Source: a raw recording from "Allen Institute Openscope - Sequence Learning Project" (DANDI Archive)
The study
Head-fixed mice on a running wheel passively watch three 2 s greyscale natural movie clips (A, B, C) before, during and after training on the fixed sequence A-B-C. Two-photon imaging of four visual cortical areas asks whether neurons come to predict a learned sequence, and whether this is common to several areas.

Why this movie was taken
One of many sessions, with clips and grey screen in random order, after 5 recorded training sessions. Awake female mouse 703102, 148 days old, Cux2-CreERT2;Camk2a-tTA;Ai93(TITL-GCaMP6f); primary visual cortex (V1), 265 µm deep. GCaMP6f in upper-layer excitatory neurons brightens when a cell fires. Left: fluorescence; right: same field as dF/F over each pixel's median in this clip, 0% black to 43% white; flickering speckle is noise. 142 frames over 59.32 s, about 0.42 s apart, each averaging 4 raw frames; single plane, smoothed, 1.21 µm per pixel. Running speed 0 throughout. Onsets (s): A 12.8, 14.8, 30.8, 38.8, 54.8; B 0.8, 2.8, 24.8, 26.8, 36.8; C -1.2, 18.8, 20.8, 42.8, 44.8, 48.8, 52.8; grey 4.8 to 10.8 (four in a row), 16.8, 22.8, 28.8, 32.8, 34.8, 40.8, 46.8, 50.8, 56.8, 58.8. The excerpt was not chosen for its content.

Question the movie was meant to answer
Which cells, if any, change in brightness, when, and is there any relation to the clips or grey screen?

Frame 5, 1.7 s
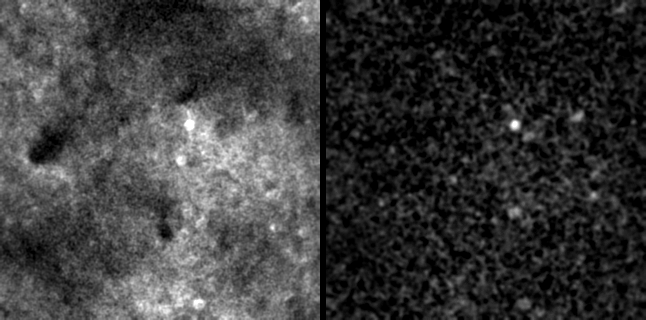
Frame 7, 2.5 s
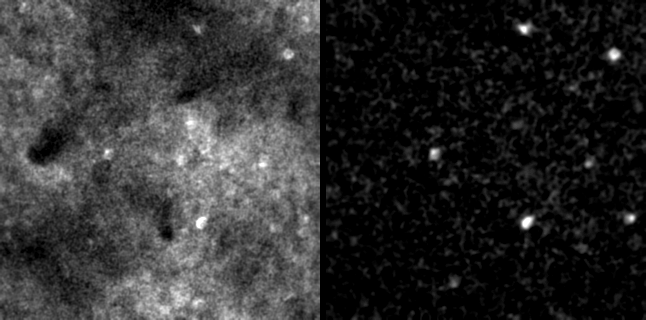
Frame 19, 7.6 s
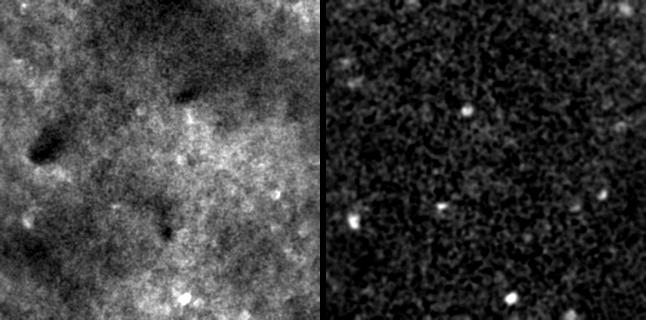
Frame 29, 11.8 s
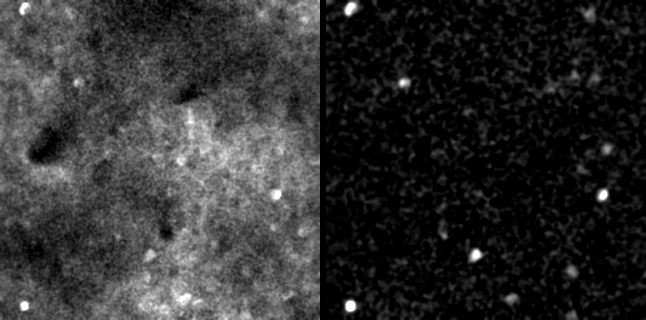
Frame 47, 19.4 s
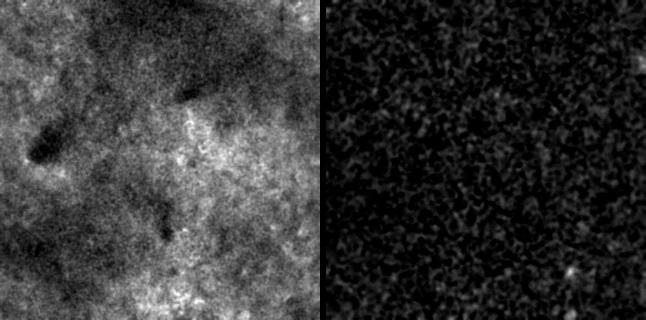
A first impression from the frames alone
One V1 neuron marks the same late moment of clip C in all seven presentations. The cell brightens 1.6 to 1.9 s into every C (0.4, 20.6, 22.7, 44.6, 46.7, 50.5 and 54.7 s), whether grey, B or C came before. In a field where most cells are unreliable, seven of seven is exceptional. Its amplitude varies (weak at 50.5 s, strong at 54.7 s), so timing is more stable than gain. It fires just before C ends, so two readings remain: tuning to a late-C image, or a learned sense of elapsed time or clip end. It is not seen at the same latency in A, B or grey, which favours an image feature.

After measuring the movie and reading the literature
Neuron marks clip C's end, not next day
One mouse visual-cortex cell lit up just before the end of the same two-second film clip in all seven showings within a minute, but in a minute filmed the next day the same cell was still active yet gave no clear response at that moment in any of six showings, one being borderline.

The tests that would settle the cause could not be run: no clip images, eye tracking, whole session or secure pre-training match. What follows concerns 1 cell among 87 active spots, 7 C showings on one day and 6 on the next.

A V1 neuron just below the central vessel gap does what the first reader said. In 7 of 7 showings of clip C it brightens 1.6-1.9 s after onset by 14-29% dF/F; at that latency no A, B or grey showing exceeds 8%. The signal is soma-shaped, survives local neuropil subtraction, and comes without image shift. Allowing for a search of all spots, clips and windows, p is 0.0007. Onset fits before the clip ends, so it is not an offset response. The cell is not silent otherwise: one separate B event, and a long bright period into the B after the first C.

Two parts of the reading need trimming. Seven of seven is not unique: another cell passes in all seven C trials near 1.0-1.4 s. With 0.42 s frames, 'timing steadier than gain' can hardly be judged.

The informative test is the next day. The same soma is recognisable (patch correlation 0.97, footprint correlation 0.97) and flashes up to 46%, yet it reaches 10% in 0 of 6 late-C moments, with one borderline at 9.5% (p=0.0006, or 0.005 if counted). A second reliable C cell also loses C and responds to B, while one C spot keeps its preference. Population patterns across days did not pass shuffle, so this is no measure of drift.

The likeliest account is ordinary: a feature late in clip C drives the cell in this minute, and the response then varies with drift, gaze or state. That is inference. Movie response events that appear and vanish between sessions are published, nearest in PMC8397766, with PMC8397750 and PMC10619982. What is left as new is a single example over one day in a sequence-trained mouse. Because each day is one short excerpt, waxing and waning within a session could produce it too.

A general sense of elapsed time is disfavoured, since A, B and grey last equally long. A learned marker for the end of A-B-C is not excluded but has no positive support: the next-day absence counts against it, and the pre-training movie shows no convincing response where the soma match is insecure and the mouse was running. The dataset record reports no such cell, and I found no paper from the project.

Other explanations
1. General elapsed time or clip end (0.02). Against: nothing at late A, B or grey of equal length. 2. Learned end of the trained A-B-C sequence, or anticipation of A (0.05). For: C is the last trained item; 5 training sessions. Against: absent next day in the equally trained mouse; other cells fire mid-clip. Not excluded, since the pre-training match is insecure. 3. Clip-offset or next-stimulus response (0.03). Against: onset before 2 s under all three time-stamp conventions; followed by B, C, grey, C, grey, grey, A. 4. Motion, focus or neuropil (0.01). Against: shifts <=0.1 px, local subtraction, soma shape. 5. Chance from searching many cells (0.02). Against: field-wide p 0.0007; but any perfect separation arises in 1.8% of shuffles. 6. Gaze or arousal locked to late C as the driver (0.05). No eye data; untested. 7. For the next-day absence only: wrong cell or plane (0.03). Against: NCC 0.97 and coincident active footprint, correlation 0.97, though nominal depth differs by 10 um. 8. For the absence only: missed by sampling (0.02). Against: every C trial has a frame between 1.4 and 2.0 s, and the window to 2.3 s was also searched.

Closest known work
NEAREST: PMC8397766 (Marks & Goard 2021; opened, passages). Same: individual movie response events appear and disappear across sessions in mouse V1 cells. Differs: weekly sessions, 30 s movie, no sequence training. PMC8397750 (Xia et al. 2021; opened, passages). Same: sparse, precisely timed movie episodes in V1 L2/3 with gain unstable across sessions. Differs: weekly intervals, 30 trials per session. PMC10619982 (Purandare & Mehta 2023; opened, passages). Same: about 97% of V1 cells have movie selectivity at particular segments, also in still mice. Differs: electrophysiology, one session. PMC10849505 (Knudstrup et al.; opened, passages). Same: multi-day sequence training in V1 L2/3 with learned timing. Differs: 250 ms gratings, population effects; it is the precedent for the learned-timing rival. PMC7018721 (abstract only): sparse, reliable V1 responses to natural images. LEFT AS NEW: only one example of a 7/7 response at a fixed late-clip moment that is absent in six trials a day later, in a sequence-trained mouse.

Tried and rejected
Motion: rejected. Saturation: affects only the left panel. Neuropil: rejected. Offset-response model: rejected. Amplitude set by frame phase: r=0.02 over all trials, 0.62 without the first; inconclusive. A pre-training neighbour with weak late-C rises in 4/4 trials registers about 10 px away at (x200, y127), where the main movie shows 0-7% at late C; rejected as the same cell. First cross-day population correlation (A 0.42, B 0.37, C 0.04) was driven by a shared global signal; with it removed none passes shuffle. Earlier AUC-only null (95% 0.976, max 1.0) replaced by the gap statistic. 'Exceptional': weakened, because a second cell is also 7/7. Wrong cell next day: footprint test speaks against it. PROCESSING: averaging 4 raw frames, spatial smoothing and per-pixel median baselines act alike on all clips and could not create a C-locked soma signal, but they blur latency to about 0.4 s, hide faster jitter, and may hide weak next-day responses; the median is set per movie, so amplitudes across days are only roughly comparable. The 1-min excerpt, unselected for content, could make a response that waxes and wanes within a session look like 7/7 one day and 0/6 the next. Single plane, no projection.

